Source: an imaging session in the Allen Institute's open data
# Cells that fade and cells that build: visual cortex meets eight new pictures

When a picture is flashed again and again, visual cortex is expected to tire of it. In this mouse, seeing a set of pictures for the first time, some excitatory cells did tire, mostly within one flash. Others did the opposite. They answered the first flash weakly and doubled their response over the next four seconds, so that the work of representing an unchanging picture shifted from some cells to others.

Two further things stood out. The cortex represented three of the pictures very clearly, yet the mouse seldom acted on them. And in many single cells, part of what looked like unreliability followed small shifts of the eye.

## The circuit and the experiment

Primary visual cortex (V1) is the main cortical recipient of signals from the eye. The lateromedial area (LM) lies beside it and is one of its chief targets. In the upper layers of both, excitatory neurons respond to features in a small part of the visual field, excite one another and pass the result to other areas. Local inhibitory cells regulate how strongly they fire.

The Allen Institute imaged both areas at once in a six-month-old female mouse whose excitatory neurons made the calcium indicator GCaMP6f, which brightens when a cell fires. There were 269 usable cells in V1 and 79 in the dimmer LM field, where some may be dendrites. They were sampled about 11 times a second and lay about 275 µm deep, probably in lower layer 2/3. The surrounding mesh of axons and dendrites, the neuropil, gave a separate measure of pooled local activity.

A natural picture appeared for 250 ms every 750 ms, with grey in between. After a series of typically 12 flashes it changed to another, and a lick within 750 ms earned water. About one flash in twenty was left out. The mouse had learned this task with other pictures, and all eight used here were new to it. The task lasted an hour, with grey screen before and after and a short film at the end. The mouse ran for 94% of the task, at a median of 39 cm/s, so these results describe an active, aroused cortex.

## Each picture recruits its own small group

Just over half of the cells clearly preferred some pictures to others, brightening by more than 4%: 142 in V1 and 43 in LM. Many of the rest showed fainter preferences. Of the 185 clearly selective cells, 143 answered only one picture with more than half their best response. The code was sparse but ample. Activity 100 to 300 ms after a change identified the new picture on 97% of held-out trials, where chance is 12.5%.

Both areas reached half their peak fluorescence about 170 ms after a new picture appeared, and any lead of V1 over LM was too short to resolve. The typical cell peaked at 310 ms. A minority of 25 cells peaked after 500 ms, well into the grey interval, and may be driven by the picture's disappearance. Cells kept their place in this order from the first half hour to the second (rank correlation 0.82).

In LM, a weak response may often have meant that the right feature was missing from so small a picture set. Of the 36 LM cells without a clear preference, 25 followed the film repeatably, although only 25 of 127 such V1 cells did. The film also added motion, and the mouse mostly stood still for it.

## Some cells fade in one flash while others build over six

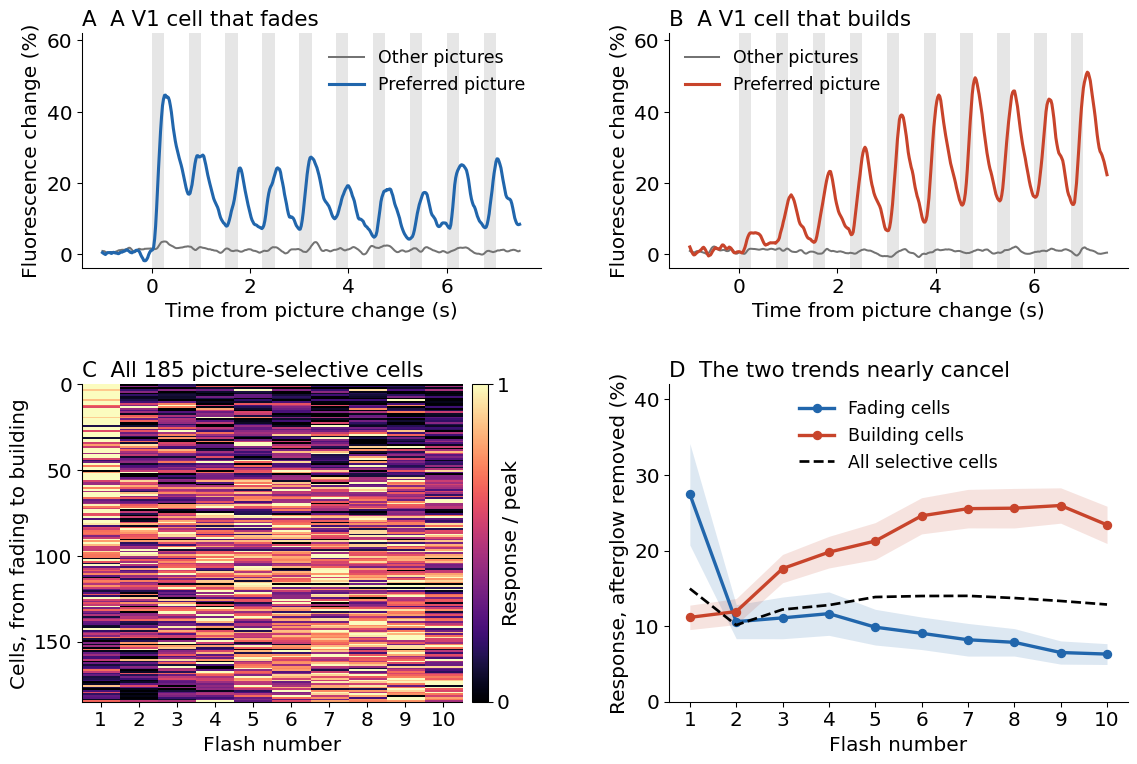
*A, B: two clear examples, averaged over series; grey bars are flashes. C: cells ordered on half of the series and shown on the other half. D: fading and building cells, likewise measured on held-out series.*

A change produced the familiar burst. In its first 300 ms, inferred firing was 1.75 times that for a repeated flash in V1 and 1.9 times in LM, and the neuropil response roughly doubled. This average hid opposite behaviours.

Between the first flash and the fifth to tenth, 33 selective cells weakened significantly and 37 strengthened. These responses cover the whole flash cycle and discount the afterglow of earlier flashes. The remaining 115 cells lay in between, so the two groups are the ends of a continuum. A cell's position on it was stable between the two halves of the hour (rank correlation 0.63).

The two processes ran at different speeds. Fading cells lost about 60% of their response by the second flash and settled at 29% of the first. Building cells barely changed on the second flash, then climbed to 2.2 times their first response, levelling off around the sixth or seventh. Both states survived an omitted flash, which leaves 1.25 s of grey. After that gap, building cells kept 92% of their response and fading cells had not recovered.

Among selective V1 cells viewing their preferred pictures, the trends roughly cancelled, and the summed late response was 1.1 times the first. In LM fading prevailed and the ratio was 0.7. Across all cells and pictures, inferred firing over the whole flash cycle fell even in V1, by about 30%. The picture remained identifiable on 96% of late flashes, and the late pattern of activity was similar enough to the first to identify that too.

The mouse often stopped after a change and then sped up again, which could mimic both trends. Stopping did deepen the first step of fading: the loss by the second flash was about 75% when the mouse braked and 40 to 55% when it ran on. It did not explain the build-up. Building cells picked from other series still grew 1.5- to 2-fold when the mouse ran on without licking. The growth also persisted when the eye stayed still.

The indicator is the more serious rival, because calcium accumulates. The counts above assume the typical decay measured in these cells, about 0.7 s, but building cells decayed more slowly than fading cells. With an assumed decay of 1.5 s, 34 of the 37 still grew, yet only eight cells in all did so significantly, and V1's ratio fell to 0.7. Some cells very likely do build, as the growing peaks in panel B suggest. The size of each group and the exact balance are uncertain.

Other work offers mechanisms. A model with depressing synapses, which weaken with use, reproduces fading in this task (Hu et al., 2021, PLoS Computational Biology). During a sustained grating, V1 contains about equal numbers of depressing and sensitizing cells, and the outcome depends on the balance of input from parvalbumin and somatostatin interneurons (Heintz et al., 2022, Nature Communications). This session shows a similar split with natural pictures, carried across blank intervals. A reasonable guess is that fast synaptic depression produces the fading and a slower withdrawal of inhibition produces the building. Fading cells would then signal that a picture has just arrived, and building cells that it is still there.

## The cortex signals changes that the mouse ignores

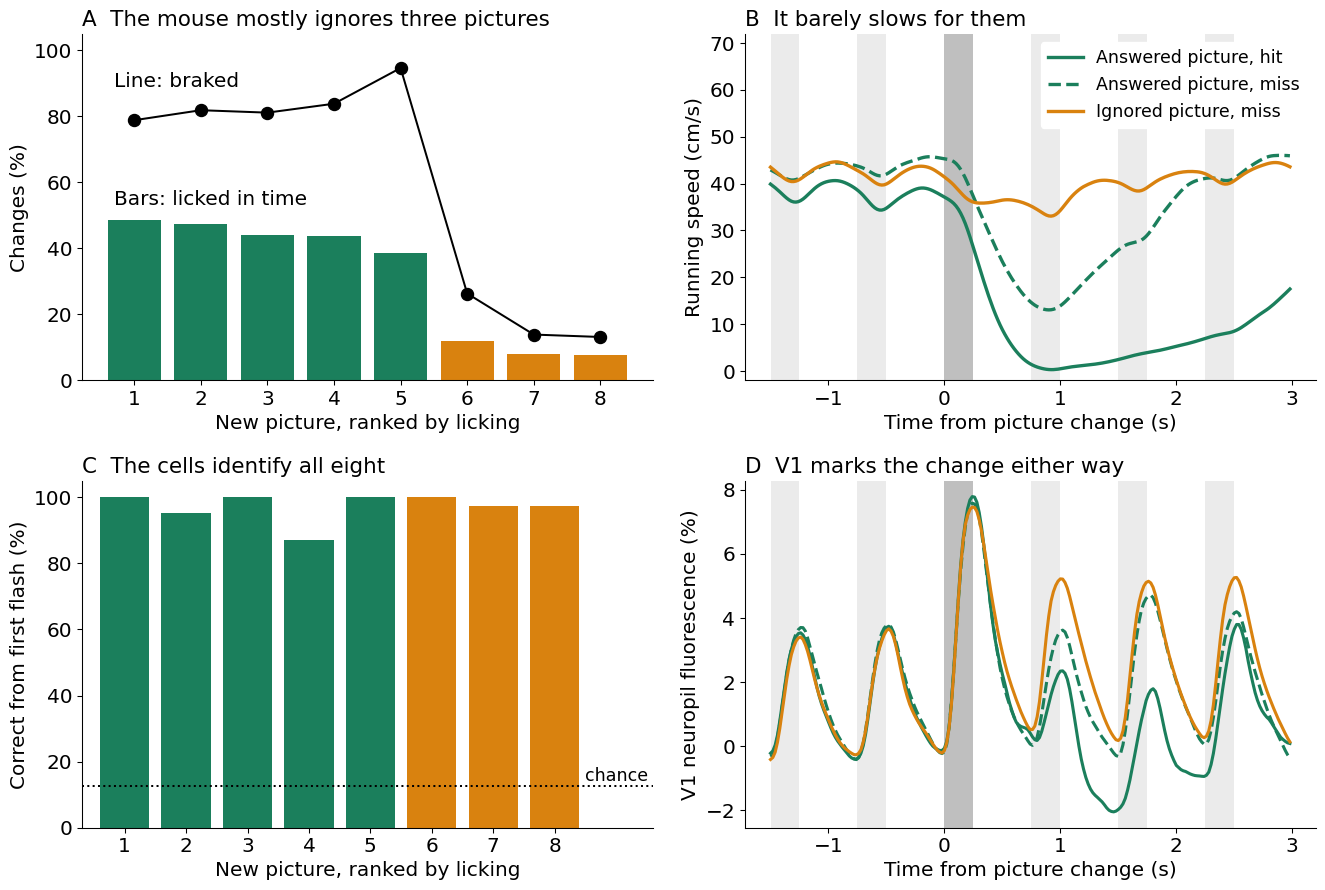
*Green marks the five pictures the mouse usually reacted to, orange the three it mostly ignored. In B and D the dark bar is the first flash of the new picture.*

The mouse licked in time for only 98 of 315 changes, and for 2 of 48 sham changes. Its failures were far from random. It caught 44% of changes to five of the pictures and 9% of changes to the other three, or 58% and 12% outside a 12-minute lapse in which it caught none. The same three ranked lowest in the first half hour, and in the second the gap was wider, 55% against 5%.

Its legs showed the split more sharply. It braked to less than half its speed after 84% of changes to the five answered pictures, 18% of changes to the three ignored ones, and 3% of ordinary repeats. Braking began about 180 ms after the change, well before the median successful lick at 580 ms. Many misses of the answered pictures were merely slow: in 46 of 109, the lick came within a second. Even when no lick came, the pupil widened by 2.7% after an answered picture. After an ignored one it did not widen, and the mouse slowed only from 44 to 39 cm/s.

The recorded cells showed no matching blind spot. They identified an ignored picture on 98% of first flashes and an answered one on 96%. Their pattern separated a change from a repeat at least as well for ignored pictures (0.89 against 0.79, where 0.5 is chance and 1 is perfect). The V1 neuropil brightened by 6.9% for both kinds. Because the mouse hardly changed its movement for ignored pictures, that burst is unlikely to be a product of braking or licking. The picture that drove both areas least was among those the mouse caught most often.

Two results do point towards a link with behaviour. Ignored pictures kept V1 cells more active during repeats, so the first flash stood out less, by a factor of 1.5 against 2.0. LM showed the reverse, however. Also, among answered pictures, early firing was 15 to 18% higher on hits than on misses. Allowing for time, speed, pupil and eye position left no reliable difference in V1 and a marginal one in LM. The large difference came afterwards: while the mouse stood and drank, activity in both areas fell to half its usual level.

Unequal detectability of pictures is known in this task (Hu et al., 2021). Here it did not arise from a lack of information in these two patches of cortex. One guess is that downstream circuits, trained on other pictures, give little weight to the cells that these three recruit. Another is that the mouse relied on a part of the screen that the recorded cells do not see.

## Small shifts of the eye switch cells on and off

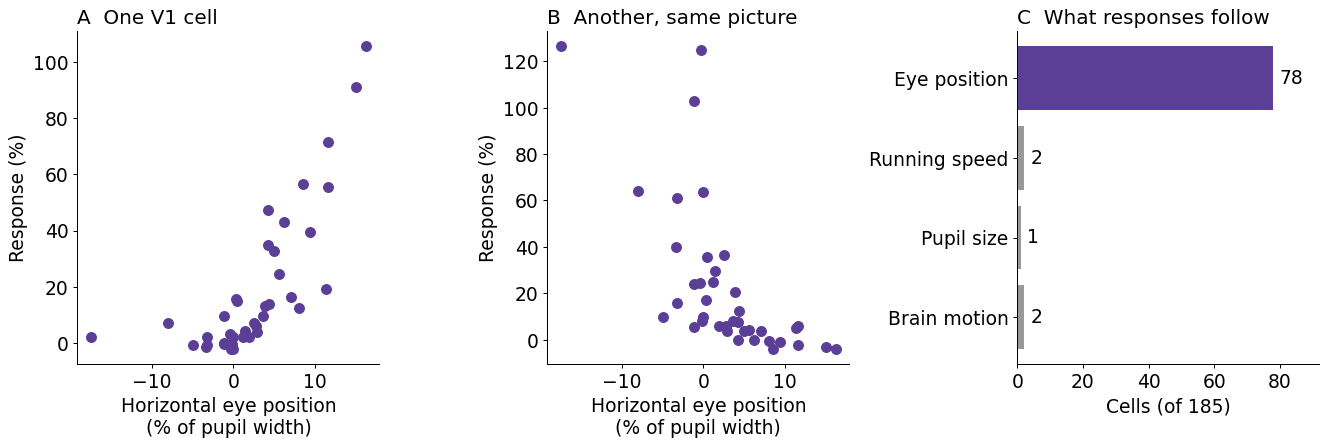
*A, B: two clear examples from V1 that prefer the same picture; each point is one series of flashes. C: numbers of selective cells whose response varied significantly with each factor from series to series.*

Many cells answered their preferred picture vigorously in one series and hardly at all in the next. For 78 of the 185 selective cells, this variation followed the horizontal position of the eye, which typically explained a fifth to a quarter of it. When the eye record was shifted in time, no more than three cells passed the same test. Running speed, pupil size and brain motion each accounted for only one or two cells, while about one cell in five drifted up or down over the hour.

The effect was large for so small a movement. The outer thirds of the eye's positions were separated by about an eighth of the pupil's width, probably a few degrees of gaze. On held-out series, sensitive cells responded four times as strongly on their favoured side as on the other, with fluorescence changes of 20% against 5%.

No direction was better overall: 36 cells favoured one side and 42 the other, and cells preferring the same picture often disagreed. Eye position had essentially no effect while a cell's ineffective pictures were showing. When the eye jumped in the middle of a series, responses rose or fell in the predicted direction within two flashes. The dependence was found in 46% of selective V1 cells and 30% in LM, a difference too small to be sure of.

The likely mechanism is simple. A shift of the eye slides an edge or texture into or out of a cell's receptive field, and the firing threshold magnifies the difference. The population as a whole tolerated this: patterns recorded with the eye to one side identified about 91% of flashes with it to the other. Arousal should not be dismissed in general, since it hardly varied here: pupil diameter fluctuated by only 4%. Flash by flash, running did affect about one selective cell in ten, and responses were 30 to 55% larger during fast running than near standstill.

## A few LM cells carry the excess of the first minutes

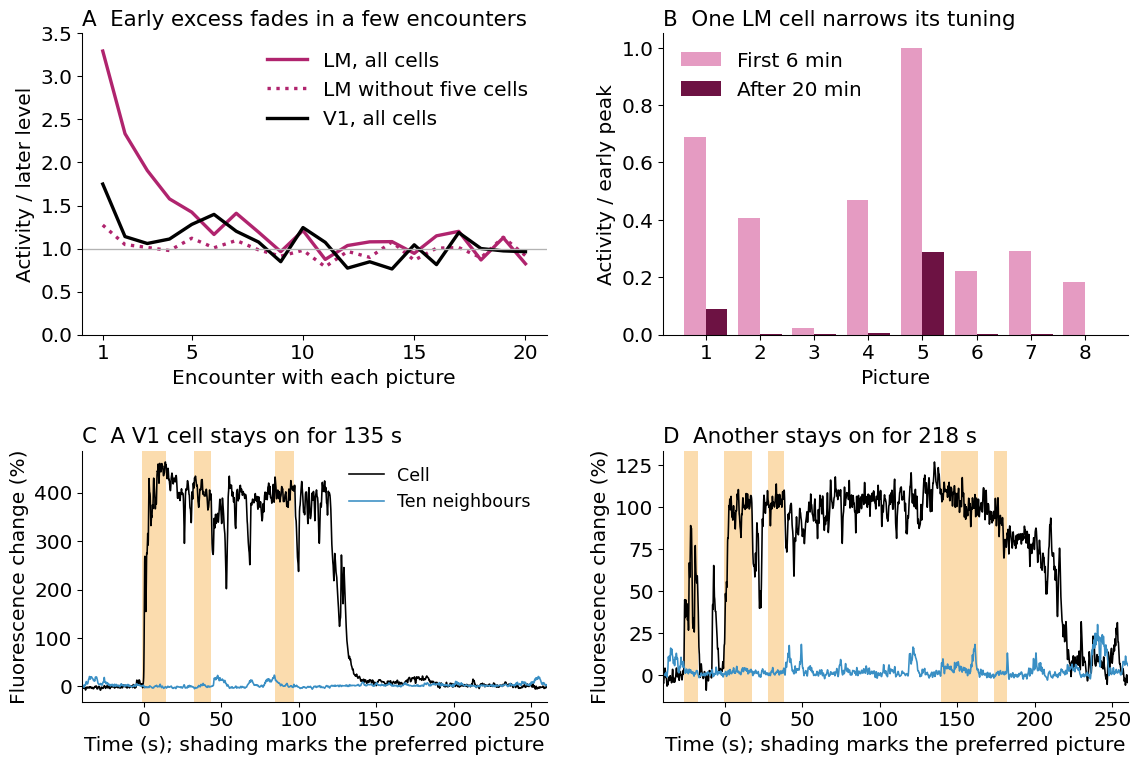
*A: inferred firing during successive series of each picture, relative to the level from the eleventh series on. B: the LM cell that contributed most. C, D: two prolonged episodes in V1, described below.*

On first meeting each picture, LM cells together were 3.3 times as active as they were later. The factor fell to 2.3 on the second encounter, 1.9 on the third and 1.4 on the fifth, all within nine minutes. V1 began at 1.75 and was near its lasting level by the second encounter. LM's early excess remained more than twofold at matched running speed, pupil size or eye position. Bleaching does not explain the decline, since resting fluorescence rose by about 10% over the hour.

This was not a property of LM as a whole. Five cells supplied 93% of the net excess, and one alone supplied 60%. Without those five, LM began at only 1.3 times its later level. The neuropil showed the same modest early excess in both areas, about 1.4-fold.

The leading cell at first answered seven of the eight pictures. After twenty minutes it answered two, and its best response had fallen to 29%. It had been almost silent on the grey screen, so it needed the pictures. Three of the other four, however, were also very active in the first half minute of imaging, before any picture appeared. They may respond to any new situation.

Excitatory cells are known to be more active for novel than for long-familiar pictures, and novel pictures drive VIP interneurons, which can release excitatory cells from inhibition (Garrett et al., 2020, eLife). A waning of that release could push weak inputs below threshold and narrow a cell's tuning as seen here. With no familiar pictures in the session, though, novelty cannot be separated from the start of the task itself, which also brought five free rewards.

## A missing flash excites a few cells that like grey

An omitted flash produced no population burst. Only 11 of the 348 cells, six in V1 and five in LM, brightened significantly during the gap. All 11 ranked in the most active third of cells during the long grey periods, when no flash was due. Such cells were already brightening towards the end of ordinary gaps, until the next flash cut them short.

They did more than return to their level on grey, however. During an omission their inferred firing was about three times that level. The simplest guess is that each flash inhibits them and they rebound, further when the grey lasts longer. That would need no expectation of the next flash, although this session cannot rule one out.

## Two V1 cells stayed on for minutes

Twice, 39 minutes apart, a single V1 cell switched on and did not switch off. One stayed bright for 135 s, at about five times its resting fluorescence. The other stayed at about twice its resting level for 218 s. No other episode in any cell lasted longer than 39 s.

Both episodes began within the first few flashes of the cell's preferred picture, the same picture in each case, and then persisted through all eight pictures. The ten nearest cells and the pooled neuropil stayed near their usual levels, which argues against a shift of focus or a local seizure. Both cells returned to baseline, and one, a building cell, went on to answer its picture many more times.

In slices of rat prefrontal cortex, cholinergic stimulation lets layer 2/3 cells sustain firing that outlasts their input (Hagger-Vaughan et al., 2024, PLoS One). A similar self-sustaining current, in a mouse that runs constantly, is one guess. A temporary failure to clear calcium is another, and imaging cannot tell them apart. Mice of this genotype occasionally show epileptiform activity, which often spares visual cortex (Steinmetz et al., 2017, eNeuro). No large field-wide events appeared on the grey screen here, but two episodes are too few to call this normal physiology.

## What this adds up to

In this one mouse, the identity of a picture could be read from the population almost without fail, while the contribution of each cell kept changing. It depended on how many times the picture had just been flashed, on where the eye pointed and, most strikingly for a few LM cells, on how early in the hour it was. A reliable code did not guarantee action. For three of eight new pictures, a clear cortical signal of change was present and seldom led to a lick.

